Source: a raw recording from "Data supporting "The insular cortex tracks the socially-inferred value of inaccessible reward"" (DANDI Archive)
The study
Male mice learned that a cue predicts chocolate milkshake. On separate days the cue came with the reward out of reach while three, one or no other mice could get it; a touch and pain test followed each session. The authors ask how the insula represents a reward only others can reach, and whether exclusion changes responses to pain.

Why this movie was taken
It is one of many recordings across mice, ranks and conditions, not chosen for its content. Awake wild-type C57BL/6J male Cage20-M4, lowest rank, is in the test after exclusion with three mice having access. A one-photon miniscope images the anterior insular cortex through a GRIN lens; GCaMP7f brightens when neurons are active. Left: fluorescence. Right: same field, dF/F against each pixel's 25th percentile in this clip, black -6.8% to white +56.3%. The clip runs 0 to 59.7 s (200 frames, about 0.3 s apart, 3 raw frames averaged), from 7.0 min into a 22 min recording. A 2.0 g von Frey filament was applied at about 14.9 s. Scale not recorded. The stored movie was motion-corrected, 8-bit and apparently spatially filtered: dF/F is relative and dark halos may be artefacts. The animal is not shown.

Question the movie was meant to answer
Does activity in the field change around the filament touch, and if so, where and when?

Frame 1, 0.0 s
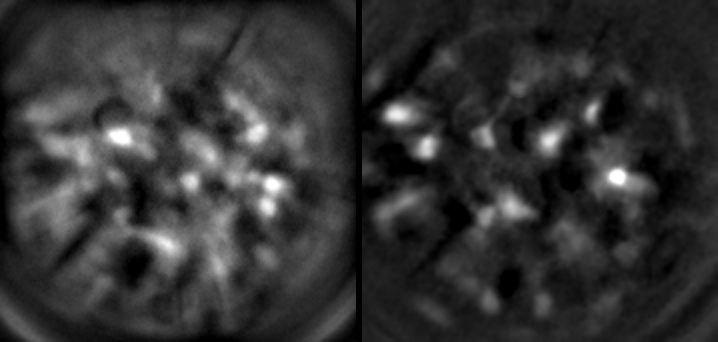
The anterior insula of this awake mouse is already active about 15 s before the touch, with a sparse set of neurons carrying raised calcium while most of the field stays near its own low level. In the dF/F view, roughly half a dozen compact, soma-like spots stand out, the strongest on the side of the field away from another active pair. A faint thread running from one cell to a dimmer spot may be a dendrite, though one frame cannot settle that.

When a cortical neuron fires, calcium enters through voltage-gated channels and GCaMP7f brightens, then fades over roughly a second or less after a brief burst, so each spot reports recent spiking. One-photon light also collects out-of-focus cells and neuropil, which probably make the hazy patches; the dark streaks in the fluorescence view are probably blood vessels.

In other work, the insula combines touch and pain input from the thalamus with bodily, emotional and social signals through its links with the amygdala and prefrontal cortex. The 2.0 g filament presses on skin mechanoreceptors and perhaps nociceptors, so the test is whether this network responds after exclusion. Any response must stand out from this ongoing activity, whose cause is unknown because the animal's behaviour is not shown.

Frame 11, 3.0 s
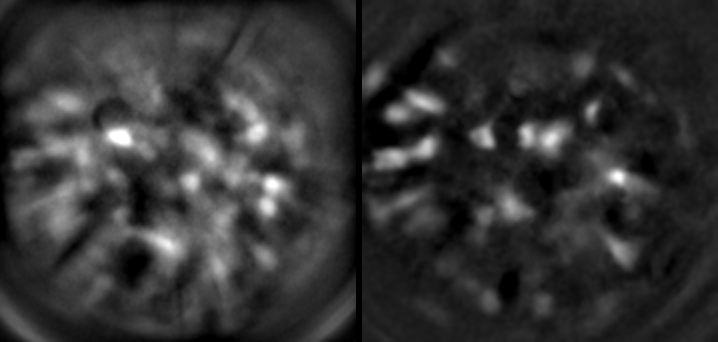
The active set in the insula is turning over, still about 12 s before the touch. At least three neurons or processes join from roughly 1.5 s and climb through 3.0 s, each beside an already active cell: one next to the fading bright cell at the field's edge, one beside its partner, and one touching the central cell. That last one lights up where the field had been dark, so the patch was probably a quiet neuron, perhaps deepened by the filter halo. A fourth signal, below the strongest cell, sharpens by 3.0 s.

Meanwhile the edge cell loses over a third of its signal and the strongest cell begins to dim. GCaMP7f rises faster than the recruits' ramps, so they are probably firing repeated spikes that build up calcium. The dimming is slow too: in mouse visual cortex the indicator falls by half in well under half a second in most cells [PMC10060165]. Firing that tapers off would fit, but so would slow calcium clearance, so a slow fade alone does not show continued spiking. Because neighbours rise while others fall, a uniform brightness or focus change is unlikely. This turnover sets the baseline any touch response must exceed.

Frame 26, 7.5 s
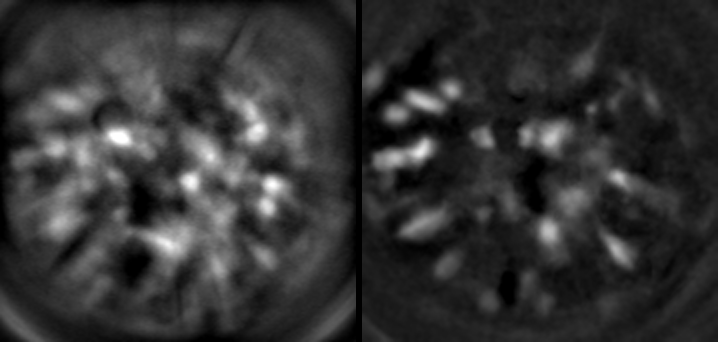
The insula keeps swapping members of its active set, with the touch still more than 7 s away. Three neurons switch on in different places. An elongated cell on the side of the persistent pairs climbs to about 6.0 s and then eases. A small round cell beside the upper pair emerges near 4.5 s and stays raised. A compact cell near the field's centre goes from barely visible to bright by 6.6 s. Rises spread over 2 to 3 s again suggest accumulating spikes rather than single bursts.

Meanwhile the strongest cell from the earlier frames keeps dimming, and a central patch fades almost to background. The paired cells and upper central cluster stay bright throughout, far longer than GCaMP7f takes to decay, so they are probably still firing, unless calcium clears unusually slowly here. The dark area beside the newly active central cell deepens, which could mean less activity there or a filter halo. Such staggered changes suggest ongoing local processing, although slow focus drift could contribute. Similar gradual recruitment after the touch would not by itself show a response.

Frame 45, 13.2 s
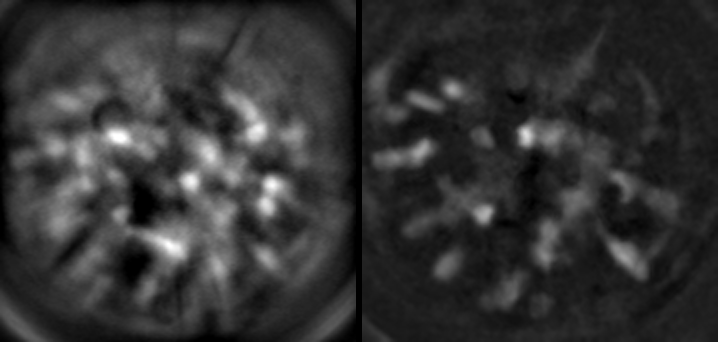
The insula is still reshuffling its activity before the touch, with onsets at about the pace seen earlier. In the upper central cluster, one neuron brightens between 8.4 and 9.3 s and stays high while its neighbour fades gradually. Most strikingly, a compact cell near the elongated one, flat until 12.0 s, climbs from 12.3 s and is bright by 13.2 s. It gains roughly 20 percentage points of dF/F per second, like the recruits at 1.5 to 3.0 s, so it is probably firing repeated spikes. Its rise starts more than 2 s before the recorded touch, so contact is an unlikely cause, although that time is approximate and the mouse could have sensed the approach.

Before that cell appears, a diffuse glow spreads beside the fading elongated cell, peaks near 11.4 s and thins. It is probably neuropil or out-of-focus cells. The paired cells and the compact central cell dim, suggesting less firing. The dark central area also lightens as nearby cells fade, supporting a filter-halo contribution, while a dark patch lower in the field gives way to modest signal. Brisk single-cell onsets therefore belong to the baseline.

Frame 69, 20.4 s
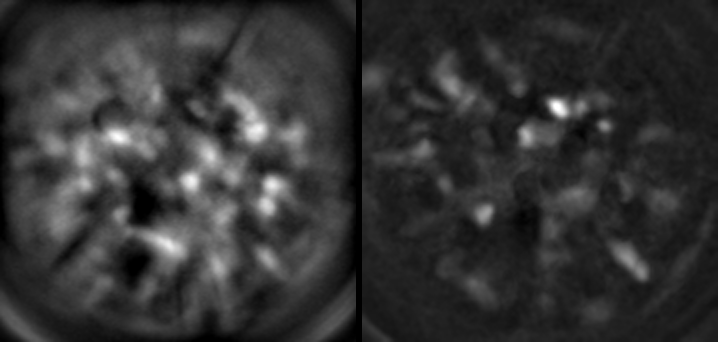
Around the touch, the insula recruits a small group of neurons near the upper central cluster, but that recruitment begins just before the recorded contact. Neighbours there glow from 13.8 s, and the neuron that comes to dominate rises from about 14.1 s, reaching 19% dF/F by 14.7 s. It pauses, then climbs steeply from 15.6 to 17.4 s, is the brightest in the field from about 17 s and eases only slightly by 20.4 s. Its pace matches recruits seen before contact. Its absolute brightening does too, so the dim background by the probable vessel does not explain it away.

The early start weakens a purely touch-driven reading, although the recorded time is approximate. The steep phase could still be a delayed response, such as arousal or a withdrawal movement. In anaesthetised mice, insular responses to tooth-ligament stimulation begin within about 0.1 s [PMC9452502], so a lag of 1 to 2 s fits direct sensory drive poorly.

A small cell at the group's end, faint since 13.8 s, steps up by 19.2 s. Two soft patches near the lower edge rise together from about 16.5 to 18.6 s. The compact cell seen at 13.2 s peaks near 14.4 s and declines. Cells join in the 3 s after contact at about the rate seen before it, so there is no surge, though the stored movie's filter could hide a uniform diffuse rise.

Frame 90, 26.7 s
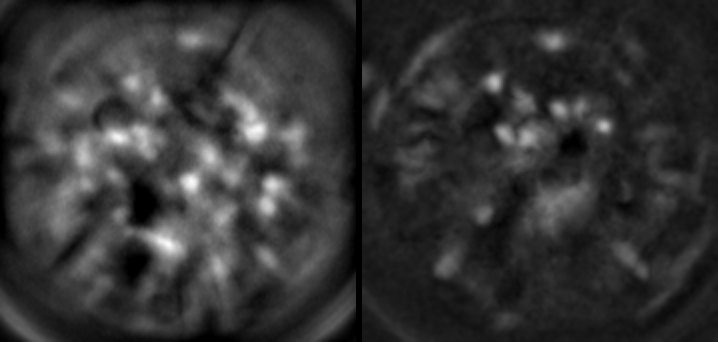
The insula passes activity from the neuron that dominated after contact to others in and around the upper central cluster, still without a field-wide surge. Strong activity, which had been thinning since before contact, is at its sparsest near 22 s. The dominant neuron falls by nearly half between 20.4 and 26.7 s, probably as firing tapers, although other cells before contact faded just as slowly. The small cell beside it strengthens near 25.8 s. A neuron in the row below emerges by 22.5 s and holds from 23.4 s. A cell at the field's upper edge climbs between 22.5 and 24.6 s, and another above the cluster is clear by 25.8 s.

These recruits start more than 7 s after contact and at different times, so they look more like continuing turnover than a direct sensory response, though a slower arousal or behavioural effect remains possible. A broad central glow also builds, probably neuropil or deeper cells. Crescents appear along the lens rim while the tissue hardly moves sideways, so a slight focus change is possible and makes diffuse changes less trustworthy than compact ones. The compact and elongated cells from before contact keep declining.

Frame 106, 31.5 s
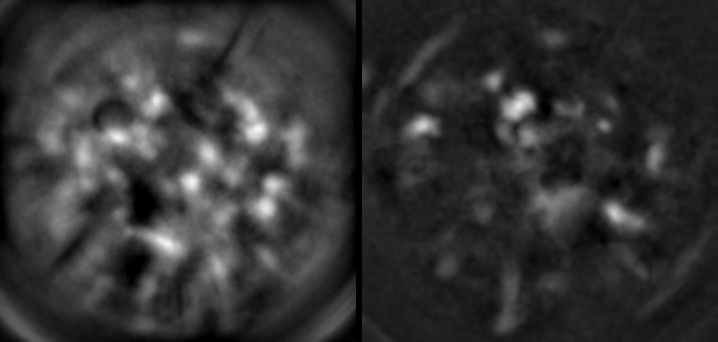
The insula now recruits neurons across the field, no longer mainly around the upper central cluster, about 12 to 17 s after contact. Within that cluster, a neuron above the row of two climbs from about 26.7 s to 30.0 s and stays high, probably through sustained firing. A cell on one flank is clear by 28.5 s and brighter by 30.0 s, and one on the opposite flank appears by 30.0 s. Beside the adjacent bright pair, an elongated signal is faint at 30.0 to 30.6 s, then jumps by 31.5 s, which suggests a burst. A streak also extends inward from the lower edge; it could be a dendrite or out-of-focus tissue.

These onsets are spread over about 4 s, so a shared input linked to arousal or movement is possible, but so is chance overlap of ordinary turnover. Their delay argues against a direct touch response. The cells near the vessel and at the upper edge fade, so activity is redistributed without a field-wide surge.

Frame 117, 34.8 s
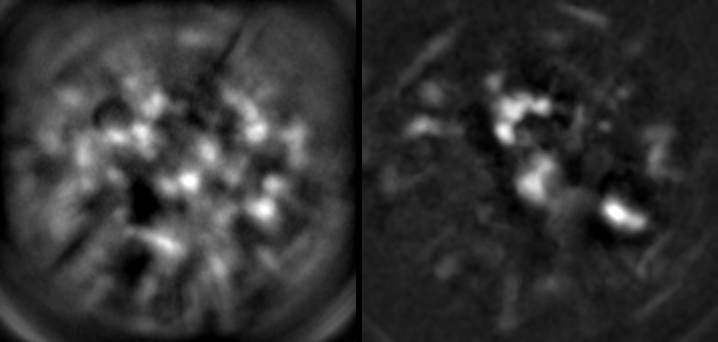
The insula now recruits several neurons close together in time, about 18 to 20 s after contact. Little changes until 32.7 s. Then, in the upper central cluster, one cell of the lower row climbs from 33.0 s while its row partner, already fading by 32.7 s, continues down. Another extends the upper row from about 33.3 s. A compact central group emerges from 33.6 s, and the elongated cell near the bright pair keeps rising to become the brightest in the field. Its continued climb points to sustained firing rather than only the burst suggested earlier.

About six sites begin within 2 s. A shared input, perhaps linked to movement or arousal, could do this, but as many joined within 2 s at the start of the clip, before any touch, so ordinary turnover is enough. The long delay makes a direct touch response unlikely. New streaks near the lens rim allow a slight focus change, although the tissue moves sideways by far less than a cell width. The opposite changes in neighbouring cells are weak evidence for competition, because the stored movie's filter offsets brightening with dimming nearby. The diffuse central glow thins as the compact group sharpens, and the dark surrounds beside the brightest cells are probably filter halos rather than inhibition.

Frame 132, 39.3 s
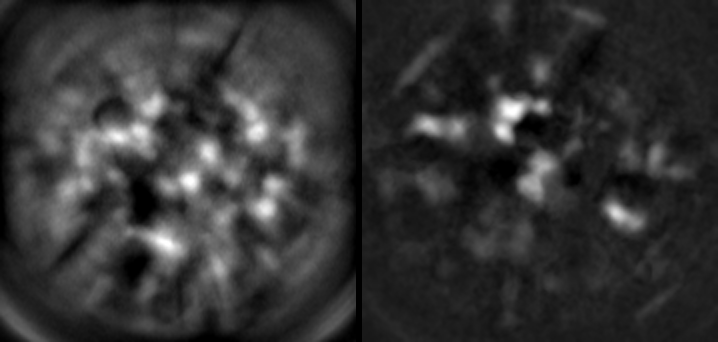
The insula holds its recent burst of recruitment in some neurons while others drop out, about 20 to 24 s after contact. The upper central cluster stays bright: its main upper-row cell gains until about 38 s as the newest cell at the row's end weakens, so firing may be shifting between neighbours. On the flank, a new cell ramps from about 34.8 to 37.5 s, and the older cell beside it, which had been fading, climbs again from 36.6 s to about 38 s, probably through repeated spikes. The elongated cell declines slowly. The central group resolves into two cells that both dim, the lower one first. A small cell above the cluster appears by 38.4 s.

A broad glow below the central group, building from 36.3 s, is probably neuropil or deeper cells. Dark patches beside the fading central group and along the probable vessel deepen together, so halos alone explain them poorly; vessel dilation or a focus shift is possible. With staggered onsets this late, ordinary turnover remains likelier than a touch response.

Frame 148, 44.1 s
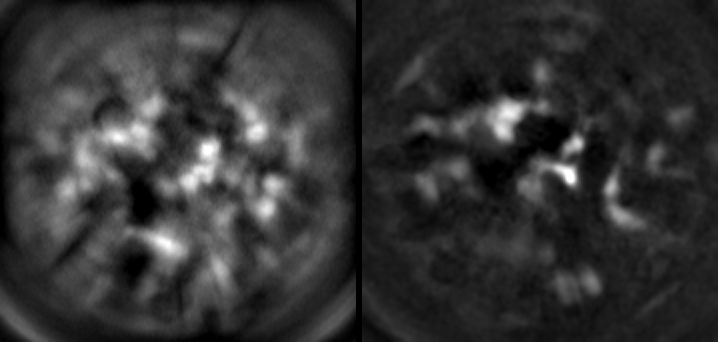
About 25 to 29 s after contact, the insula shifts its strongest activity into a new central neuron or process. A curved signal beside the fading central pair, where the tissue had been dark, appears by 41.7 s and climbs to become the brightest in the field by 44.1 s, filling the gap between two cells with bright resting fluorescence. A short neighbour strengthens with it from about 40.8 s. Ramps this slow suggest accumulating spikes. The curve may be a soma with a dendrite, or one cell's edge carved by halos.

Above the declining elongated cell, a second signal grows from about 40.5 s. Together the two form a crescent, so a neighbour is probably joining as the older cell fades, although a slight focus shift could also shape it. Near the lower edge, an elongated cell comes on weakly by about 40.8 s, holds, then steps up from 43.8 s as a partner appears beside it. Both rises are modest and start at different times, so they do not show a shared burst. The flank cells weaken and the broad glow thins, while the upper cluster stays active. This remains redistribution rather than a clear touch response.

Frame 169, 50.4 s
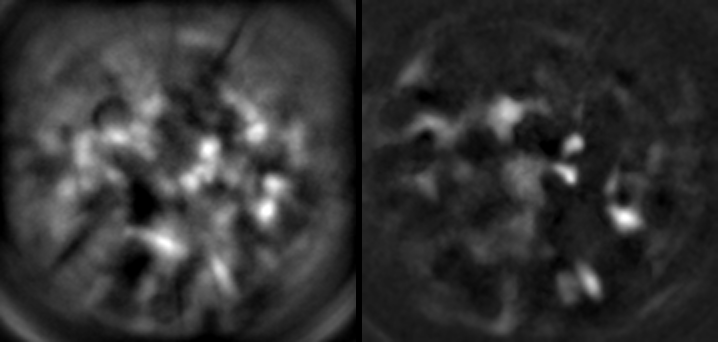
About 29 to 35 s after contact, the insula concentrates activity in a few neurons while the upper central cluster quiets. Of the two lower-edge cells, only the elongated one keeps climbing, peaking near 47.4 s in both views before easing, while its partner stays weak. Its 3 s rise suggests repeated spikes.

The crescent's lower end brightens again from about 45.6 s, forms a compact, soma-like spot by 47.4 s and strengthens through 50.4 s as the upper arm fades. The spot lies within the outline of the elongated neuron that rose near 31.5 s, so that neuron may be firing again; an overlapping neighbour remains possible. The upper arm is the separate signal. The dark gap between them is probably at least partly a filter halo. The curved central signal shrinks slowly and its short neighbour stays bright, so both are probably still firing.

A diffuse column below the central group builds by 46.2 s and broadens by 50.4 s, probably from neuropil or deeper cells. With staggered, opposing changes this late, ordinary turnover remains likelier than a touch response.

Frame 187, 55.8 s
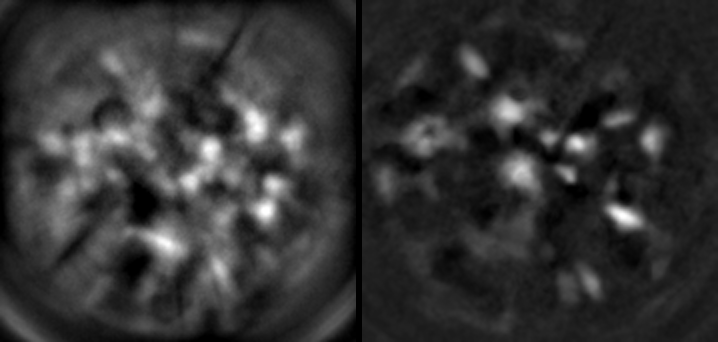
About 36 to 41 s after contact, the insula widens its active set again, recruiting neurons at separate sites rather than surging as a whole. From about 51.3 s a small cell lights up beside the curved signal's short neighbour, at the spot where an upper central cell was bright in the first seconds, so the same neuron may be firing again. One flank cell ramps from about 50.7 to 54 s. The diffuse central glow condenses into a compact, soma-like signal from 53.1 to 54.9 s, so a neuron there is probably firing repeatedly within the hazy background. An elongated cell near the vessel and an oval cell toward the upper rim follow by 54.0 and 54.9 s.

The curved signal and lower-edge cell keep fading, but the elongated neuron's site stays bright and the upper cluster regains some brightness, so its quieting was brief. On the opposite flank, an arc closes into a ring as signal grows on its open side from about 54.6 s, where one of the cells active at the start lay. Darkening along the probable vessel alongside the elongated cell fits a halo, dilation or slight focus shift. The staggered onsets still favour ordinary turnover.

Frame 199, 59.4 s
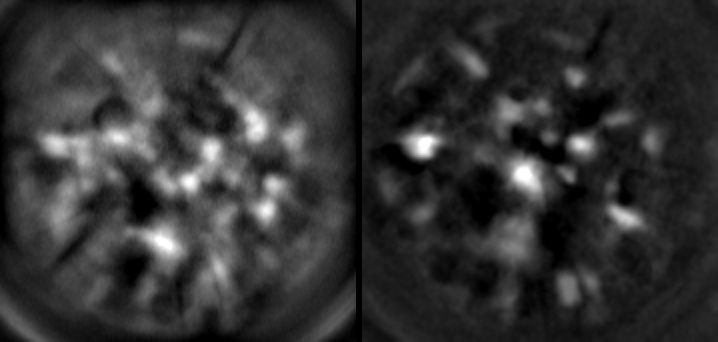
About 41 to 45 s after contact, the insula recruits several separate neurons while others quiet. On the flank, the newly lit side of the ring keeps climbing and by 58.2 s is a compact, intense signal, visible in resting fluorescence too. Its rise lasts several seconds, which favours one neuron firing repeatedly rather than a single strong burst or the whole ring acting together. It lies within a few percent of the field's width of a cell active at the start, so the same neuron has probably returned. The central soma-like cell strengthens through 59.4 s, and a small cell near the probable vessel switches on from about 56.4 s and peaks near 58.8 s. The weak lower-edge partner now overtakes its fading neighbour.

The bright cell above the central neuron and the elongated neuron's site dim, probably as firing tapers. These onsets are no more tightly grouped than at other times, so they give no good sign of a shared input. Deepening dark patches and a sharper vessel streak at 59.4 s allow some focus change or dilation.

Across the clip, activity after touch keeps reorganising as it did before, so this single trial shows no clear touch-locked response among the visible cells. A response in a few cells, or a uniform diffuse rise hidden by the filter, remains possible.

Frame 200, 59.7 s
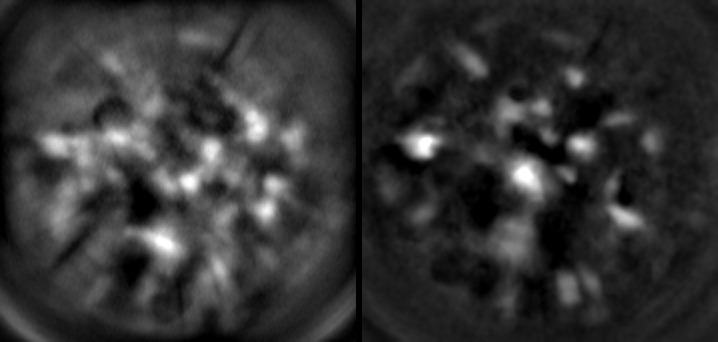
The insula keeps essentially the same active neurons over this last 0.3 s, about 45 s after contact, while one recruit continues to rise. The flank cell and the central soma-like cell stay the strongest, and the bright cell above the central one and the elongated neuron's site hold. With GCaMP7f's decay, an unchanged pattern over so short a step says little about whether each cell is still firing.

A small upper-cluster cell, at the row end that lit up near 33.6 s, brightens in each frame since 58.8 s, from 10% to 29% dF/F. That steady climb matches earlier recruits and is probably renewed spiking in the same neuron rather than flicker. The crescent's upper arm looks only slightly stronger. The vessel streak that sharpened at 59.4 s has already softened in both views without measurable sideways movement, so flicker or a brief focus change explains it better than dilation, which usually takes longer to reverse.

The clip therefore ends in ongoing turnover, with no clear touch-locked response among the visible cells; repeated touches would be needed to test individual cells.

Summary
In the insula of this awake mouse, small groups of neurons take turns being active. Firing admits calcium, and GCaMP7f reports it. Most signals build over 2 to 3 s and halve over about 7 s, far slower than the indicator, so they probably reflect repeated spiking, slow calcium clearance or both. Before the recorded contact (14.9 s), the initial cells dim while others join, including a compact cell that climbs from 12.3 to 14.1 s. One neuron near the upper central cluster starts at about 14.1 s, climbs steeply from 15.6 to 17.4 s and is down by about half at 26.7 s. Strong activity, already thinning before contact, is sparsest near 22 s and recovers by about 35 s. Around 33 to 34.8 s the upper cluster, a central group and an elongated cell rise. A central curved signal dominates near 44 s, a lower-edge cell peaks near 47.4 s, and the elongated cell's site brightens again through 51 s. Flank and central neurons dominate at 58 to 59.7 s. Haze is probably neuropil or deeper cells. The tissue hardly moves sideways, but slight focus shifts may contribute.

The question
The movie answers partly. Activity changes around the touch, but no surge among the visible cells is locked to it. About as many cells join in the 3 s after contact as in most other 3 s stretches. The best candidate is the neuron near the upper central cluster and probable vessel: brightest in the field from about 17 s, with its steepest rise 1 to 2.5 s after contact. Yet it and its neighbours were already rising at 13.8 to 14.7 s, and its pace matches onsets before contact, such as the compact cell near 13 s. The recorded time is approximate, so this order is not certain. Recruitment at 33 to 34.8 s comes about 18 s after contact, too late for a direct sensory response. The stored movie's filter offsets brightening with dimming, so a uniform diffuse response could be hidden. One touch, with behaviour unseen, cannot separate a local response from turnover, arousal or movement, or reveal any effect of exclusion.

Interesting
1. Some sites return after long silences: a flank cell active at the start becomes intense again from 55 s, a central-cluster site lights again near 52 s, and a row-end cell of 33 to 39 s rises again at 59 s. The same neurons may be re-entering a recurring ensemble. Confidence is moderate that the sites match, low that this is an organised ensemble. Test: extract cell traces over the whole session and compare repeated groupings with time-shuffled data.

2. Neighbours often change in opposite directions, as in the upper cluster (33 to 34.8 s). This could reflect local competition through inhibitory neurons. Confidence is very low, because across the field brightening is offset by dimming, as spatial filtering would produce, and small focus shifts can do the same. Test: reanalyse unfiltered data, then use two-photon imaging while manipulating interneurons.

3. Some cells with bright resting fluorescence, such as the elongated one near the lower dark patch, show little dF/F change. They may fire steadily, which the 25th-percentile baseline would hide, or simply express more indicator. Confidence is low. Test: use a whole-session baseline, electrophysiology or a calcium-independent reference label.

